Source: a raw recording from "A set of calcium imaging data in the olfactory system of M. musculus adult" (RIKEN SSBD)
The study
The authors use in vivo two-photon calcium imaging in adult mice to record sensory neuron cell bodies, their axon terminals in olfactory bulb glomeruli, and mitral/tufted cells. They compare activity during nasal airflow (natural breathing, artificial sniffing or continuous flow) and during odors.

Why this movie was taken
It is one of a series of short scans of the dorsal bulb, recording ongoing activity in mitral/tufted cell dendrites in glomeruli of an anesthetized mouse. The indicator is GCaMP3 (brighter when calcium rises). Both panels show the same 509 x 56 µm strip, 0.66 µm per pixel. Top: fluorescence in gray. Bottom: dF/F against the whole-movie mean, blurred: black no change, red to yellow to white increases, blue to cyan decreases. There are 120 frames, 0.061 s apart, from 0.0 to 7.3 s. No odor is listed; the airflow condition is not stated and sniff times are unknown. Motion and bleaching are not corrected, so drift or movement can also change the colors. Individual glomeruli are not labelled.

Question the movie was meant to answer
Without a listed odor, does calcium in mitral/tufted cell dendrites change over time, and if so, where and with what timing?

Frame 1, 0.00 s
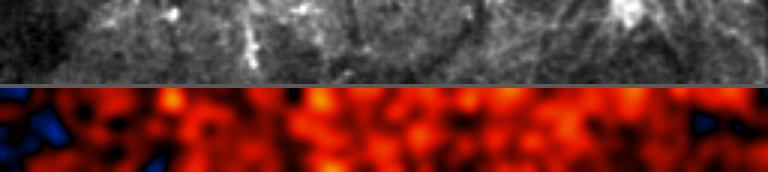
Mitral and tufted cells are the output neurons of the olfactory bulb. Each typically sends one apical dendrite into one glomerulus, where its tuft receives glutamate from sensory axons expressing a single receptor type. Depolarization and spikes that spread back into the tuft open calcium channels, so GCaMP3 brightens, smoothed by its slow kinetics. Even without an odor, airflow can drive this circuit: many sensory neurons respond to mechanical pressure as well as odorants, and the drive can follow each sniff, shaped by periglomerular inhibition. The scan asks whether such ongoing activity appears here, and whether glomeruli share its timing.

The strip shows fine, mottled neuropil, probably dendritic tufts, with brighter thick processes and one bright spot from which fibers radiate, perhaps a soma or a dendritic trunk. Dark gaps are probably vessels or unlabelled cells. GCaMP3 is already above its movie mean across most of the neuropil, with stronger patches and little or no rise in the dim tissue at one end. Calcium may therefore be elevated in many dendrites at once, as after a shared input. But a single frame cannot separate that from bleaching, which makes early frames bright, or from tissue movement; the finest speckle is probably noise. A fall and later recovery would favor activity.

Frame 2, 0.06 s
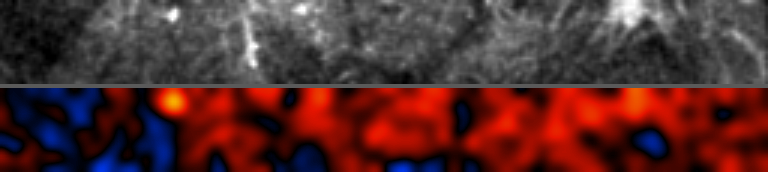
Most of the mitral/tufted cell dendrites are losing calcium together, though many still sit above their movie mean. GCaMP3 falls along most of the strip. It has slipped to or below the mean in the neuropil between the dim end and the compact bright spot, while the central neuropil and the region around the radiating processes stay raised. Averaged over the whole strip, the fall far exceeds photon noise, so only the fine pockets are probably noise. Calcium extrusion and uptake after a shared input could produce it: GCaMP3 takes about 190 ms to lose half its signal in cortical slices [PMC3465963], so part of a transient can go in a 61 ms step. Early bleaching or slight tissue movement could add to it.

The compact bright spot beside the dim end stays strongly elevated in both frames, so its signal is not single-frame noise. It may be a dendritic trunk or small soma holding more calcium than its neighbours, though a slight shift of so sharp a structure could look the same. No new activation is evident.

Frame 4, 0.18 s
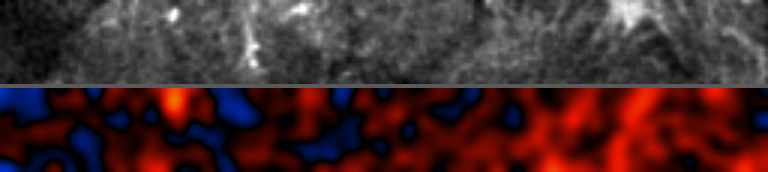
Calcium in the mitral/tufted dendrites is falling back toward its movie mean, but not equally along the strip. GCaMP3 in the central neuropil, broadly raised at 0.06 s, has dropped by 0.12 s and is now a patchwork close to the mean. Around the radiating processes and the tissue beyond them, it dips and then sits clearly above the mean again, a rebound no larger than frame-to-frame flicker.

Because the central decline has held for two steps, noise alone no longer explains it, although individual pockets still come and go. The dendrites may be clearing calcium after a shared input, with those near the radiating processes excited later or longer, as could happen if glomeruli differ in receptor drive or inhibition. Uniform bleaching would not readily produce this regional difference, but a slight tilt or focus shift could.

The compact bright spot stays raised, slightly less than before, with no fresh transient.

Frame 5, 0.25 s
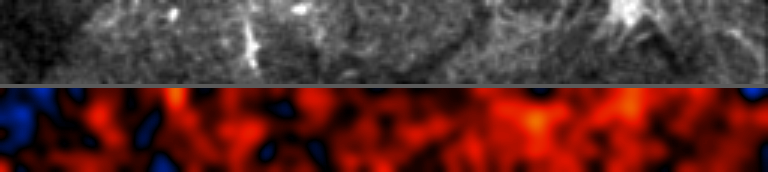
Calcium in the mitral/tufted dendrites is rising again rather than continuing to clear. GCaMP3 climbs above its movie mean through most of the central neuropil, and most strongly in the tissue between there and the radiating processes, where a pocket below the mean at 0.18 s is now among the most raised spots. This reversal weakens my earlier reading of a sustained central decline, which may have been only a brief dip.

A renewed shared input could do this: receptor-neuron glutamate depolarizes many tufts together, and GCaMP3 can begin to brighten within one 61 ms step. The dim end stays below the mean, so a uniform change in laser power is unlikely. However, the dark curved boundary beside the central neuropil also looks sharper, so a small focus shift may contribute.

The compact bright spot remains raised without a clear new transient. If the rise is synaptic, it should persist over the next few frames.

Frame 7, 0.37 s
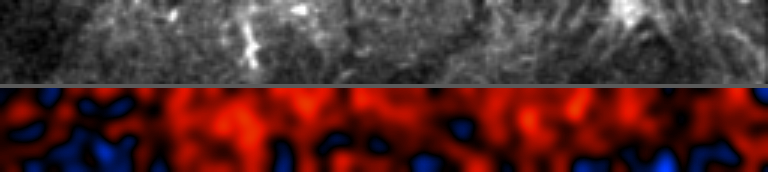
Calcium in the mitral/tufted dendrites spreads into a broader rise, then holds only in part. By 0.31 s GCaMP3 is above its movie mean from the neuropil around the slender bright process, through the centre, to the radiating processes. By 0.37 s the centre has fallen back and pockets below the mean line one edge, including beneath the radiating processes, while the tufts around the slender process stay raised.

The persistence I asked for at 0.25 s therefore appears mainly there, and the tufts between the dim end and the compact bright spot are already down at their mean. Neighbouring territories may be excited at slightly different moments, as glomeruli with different receptor input could be. One or two frames of offset is too little to establish a sequence.

The central drop is only partial, which GCaMP3 decay could manage, though noise or slight tissue movement may contribute. The compact bright spot has dimmed since 0.12 s while the tufts beside it brightened, so its calcium does not follow theirs. It may belong to a separate cell or process still clearing an earlier event.

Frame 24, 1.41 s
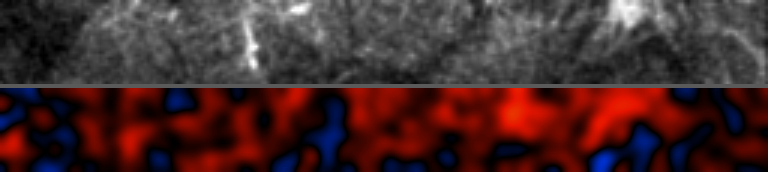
Calcium in the mitral/tufted dendrites is now rising and falling in a repeating cycle that most territories share, as a rhythmic input would cause. GCaMP3 is low through the centre at 0.49, 0.86 and 1.23 s, and raised at 0.67 s, around 1.04 s and again now, roughly 0.37 s per cycle. These repeated recoveries are the fall and return I wanted at the start, and bleaching cannot produce them.

Breathing-driven receptor input is a candidate: anesthetized rodents breathe two to four times a second, and mitral/tufted cells can lock to sniffs without odor [PMC7378796]. Sniff times are unknown here. The falls take 0.12 to 0.18 s, which GCaMP3 can partly follow with a half-decay near 190 ms in slices [PMC3465963]. Breathing-linked tissue movement is not excluded.

The tufts between the dim end and the compact bright spot turn a frame or more before the rest: they are raised at 0.55 and 1.29 s while the centre is still low, and fall by 0.74 s while it is still high. The strongest rise now lies near the radiating processes, which weakens my suggestion at 0.37 s that the tufts around the slender process are excited longer.

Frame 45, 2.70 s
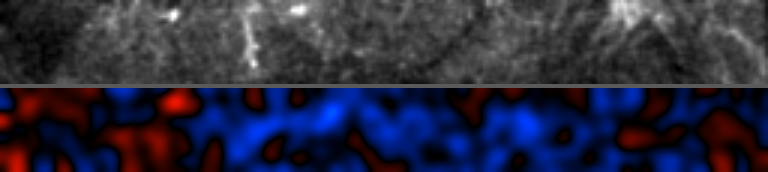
Mitral/tufted dendrites keep following the shared rhythm. GCaMP3 is low through most territories at 1.60, 1.96, 2.33 and now 2.70 s, and raised at 1.78, 2.15 and 2.45 s, so the interval stays close to 0.37 s. That pace suits anesthetized breathing, and each inhalation may excite receptor axons and, through them, many tufts. Without sniff times this remains a guess.

The tufts between the dim end and the compact bright spot again go first. At 1.66 s they are strongly raised alone, with an abrupt edge at the bright spot, while the neuropil beyond it is low; the rest joins by 1.72 to 1.78 s. An abrupt edge suits a border between two glomeruli better than a tilt of the tissue, which should change gradually along the strip. The speed of the falls does not require movement either, because GCaMP3 needs to lose only a few percent of its fluorescence per cycle, although some shift in focus may still add to the signal.

The compact bright spot brightens from 2.52 s and is well raised now while the neuropil beyond it is low, so it may be a cell or process with its own calcium event.

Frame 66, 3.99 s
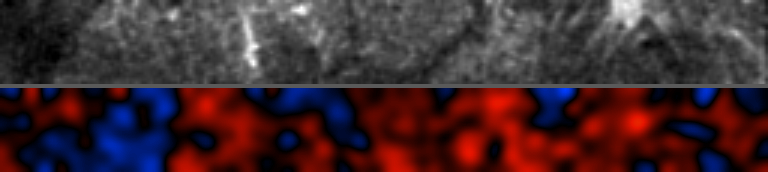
The mitral/tufted network is still cycling about its movie mean: being low at 2.70 s and raised now marks different phases, not a lasting gain in calcium. GCaMP3 was raised across most of the strip at 3.62 s, low nearly everywhere at 3.80 s, and raised again by 3.93 s. The 3.80 s low comes 1.10 s after the one at 2.70 s, or three periods of 0.37 s, so the rhythm has kept its pace.

The tufts between the dim end and the compact bright spot keep running about a quarter cycle ahead. They fall by 3.68 s while the centre stays raised, partly recover by 3.86 s while the centre is low, and are low again now; the neuropil just past the spot moves with the centre. One rocking motion of the tissue would make territories brighten together or in opposition, not a quarter cycle apart, and the processes sway sideways by only about 0.1 µm. Different receptor input or inhibition in two glomeruli is the likelier cause, though axial movement is untested.

The compact bright spot stays bright to about 3.3 s and then fades, a slow transient off the rhythm. The tufts between the slender process and the centre stay mostly low until 3.5 s, then join the 3.62 s rise.

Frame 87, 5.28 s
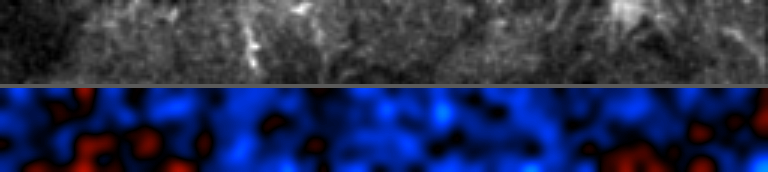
The mitral/tufted dendrites keep cycling at the same pace, but around a lower level in most territories. GCaMP3 is low through most of the strip at 4.11, 4.48, 4.91 and now 5.28 s, with rises near 4.29, 4.67 and 5.03 to 5.09 s. The swing within each cycle is about as large as before; the upswings look weak because the level they start from dropped after about 4.4 s. A shallower breath is therefore not needed. The drop is a step rather than a slow fade, so bleaching alone explains it poorly; less mean excitation, more inhibition or a small focus change could.

The tufts between the dim end and the compact bright spot do the opposite. They brighten at 4.60 s and stay mostly above their mean to 5.09 s, strongest at 4.60 to 4.66 and 4.97 s, while the neuropil past the spot is low at 4.54, 4.91 and 4.97 s. This territory is about 75 µm wide with a sharp border, close to the median glomerular diameter of 78 µm [PMC12686850], so one receptor type's axons may be driving it harder and earlier in the cycle.

A patch beneath the radiating processes is raised from 5.09 to 5.21 s and has faded now, either a local GCaMP3 transient or displacement of this high-contrast structure.

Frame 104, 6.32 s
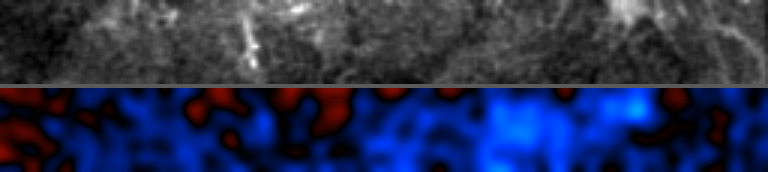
The mitral/tufted dendrites have now probably produced a calcium rise strongest in one territory. From a mostly low strip at 5.95 to 6.01 s, GCaMP3 climbs around the slender process by 6.07 s, stays raised through 6.20 s and mostly falls back by 6.26 s, while the centre rises less and only briefly at 6.13 s. The raised stretch is about 110 µm wide. One side stops at the compact bright spot, where the timing also changes, and the other stops abruptly at the edge of the central neuropil. Both look like glomerular borders, so different receptor input to neighbouring tufts is plausible; the stretch may cover more than one glomerulus.

The tufts between the slender process and the centre have stayed mostly above their mean since 5.40 s, after being low for long stretches earlier, while the centre lies mostly below its own. This slow gain, riding under the rhythm, is the opposite of bleaching.

The tufts nearest the dim end rise by 6.07 s but are low again by 6.20 s, keeping their lead. The lows still fit the 0.37 s rhythm.

The deep low now, strongest between the centre and the radiating processes, could be GCaMP3 decaying toward a lower resting level, with bleaching or a small focus change adding to it.

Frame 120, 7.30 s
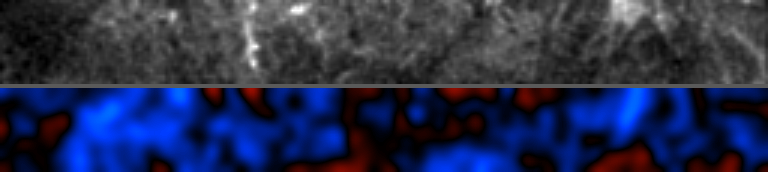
The mitral/tufted dendrites keep cycling to the end of the scan, but more weakly and less together. GCaMP3 rises only slightly between the slender process and the centre at 6.87 to 6.93 s, with most other territories still low. It is low almost throughout by 7.05 s and partly recovered at 7.18 s. That low still fits the 0.37 s rhythm, as breathing-linked input would. The weaker swing does not include the tufts beside the dim end, so it may reflect drive that differs between territories.

Those tufts rise first again, at 6.75 s, before the weak central rise. They are now deeply low, and the fall reaches past the slender process up to the edge of the central neuropil, where GCaMP3 is still near its movie mean. Their lead persists, and the edge I described at 6.32 s still separates two territories.

The core of the radiating processes has stayed below its mean since about 5.9 s. Sideways drift is too small to explain this; bleaching, slow axial drift or a real loss of calcium could. The dendritic signal therefore does fluctuate rhythmically without a listed odor. The regional timing favors a neural source, but sniff times and a calcium-insensitive marker would be needed to prove it.

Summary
Mitral and tufted cells receive receptor-neuron input on apical dendritic tufts, shaped by local inhibition, and depolarization raises the calcium that GCaMP3 reports. Airflow can excite this pathway without odor, so sniffing can pace it.

GCaMP3 started above its movie mean along most of the strip (0.00 to 0.06 s), then cycled about every 0.37 s (2.7 per second) throughout the scan. Widespread lows came at 0.49, 0.86, 1.23, 2.33, 2.70, 3.80, 4.91, 5.28 and 7.05 s, and broad rises at 0.67, 1.78, 2.45 and 3.62 s. The swing was about 5% of dF/F until roughly 5.8 s, then weakened in most territories.

The tufts between the dim end and the compact bright spot led the rest by about 80 to 90 ms, a quarter cycle. The lead ended abruptly at the bright spot, and the tufts around the slender process moved with the centre. Slower changes also respected borders: the leading tufts were raised from 4.60 to 5.09 s while most others sank, and those between the slender process and the centre were mostly low from about 1.2 to 5.2 s, then raised to about 6.9 s. A gradual overall decline suggests some bleaching.

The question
Yes, with a reservation about the source. The dendritic signal changes over time without a listed odor, cycling every 0.37 s across most of the neuropil; the dim end shows little clear rhythm. Most territories move within about 30 ms of one another, and one territory about 75 µm wide, close to the median glomerular diameter of 78 µm [PMC12686850], runs a quarter cycle ahead. The speed suits GCaMP3, whose half-decay is near 190 ms in slices [PMC3465963]. Sideways sway at this rhythm is only about 0.1 µm, far too little to cause the swings, and one rocking motion would not give a quarter-cycle offset with a sharp border. Axial movement cannot be fully excluded. Receptor identity and the link to airflow remain unknown, because glomeruli are unlabelled and sniff times are missing.

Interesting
1. The rhythm suits anesthetized breathing, at two to four breaths per second in rodents [PMC7378796], and could mean that inhalation drives many tufts together. The rhythm is certain; a neural origin is likely but unproven. Record breathing, add a calcium-insensitive red marker, and block nasal airflow while the animal breathes through a tracheal tube; a movement artifact should persist.

2. One glomerulus-sized territory leads its neighbours in every cycle (clear at 1.66, 3.68 and 4.97 s). Earlier receptor input or different inhibition could do this; odor responses also have glomerulus-specific latencies in juxtaglomerular cells [PMC6397951]. A long lag would look the same as a short lead in a steady rhythm. Confidence in the offset is high, in its cause low. Map glomeruli with odors and vary the breathing rate to tell lead from lag.

3. The compact bright spot brightens from about 2.5 to 3.3 s, off the rhythm, without moving or changing the tufts around it. It may be a single cell or process with its own calcium event, though a local focus change is possible. Confidence is low to moderate. Volumetric imaging with a structural marker would decide.

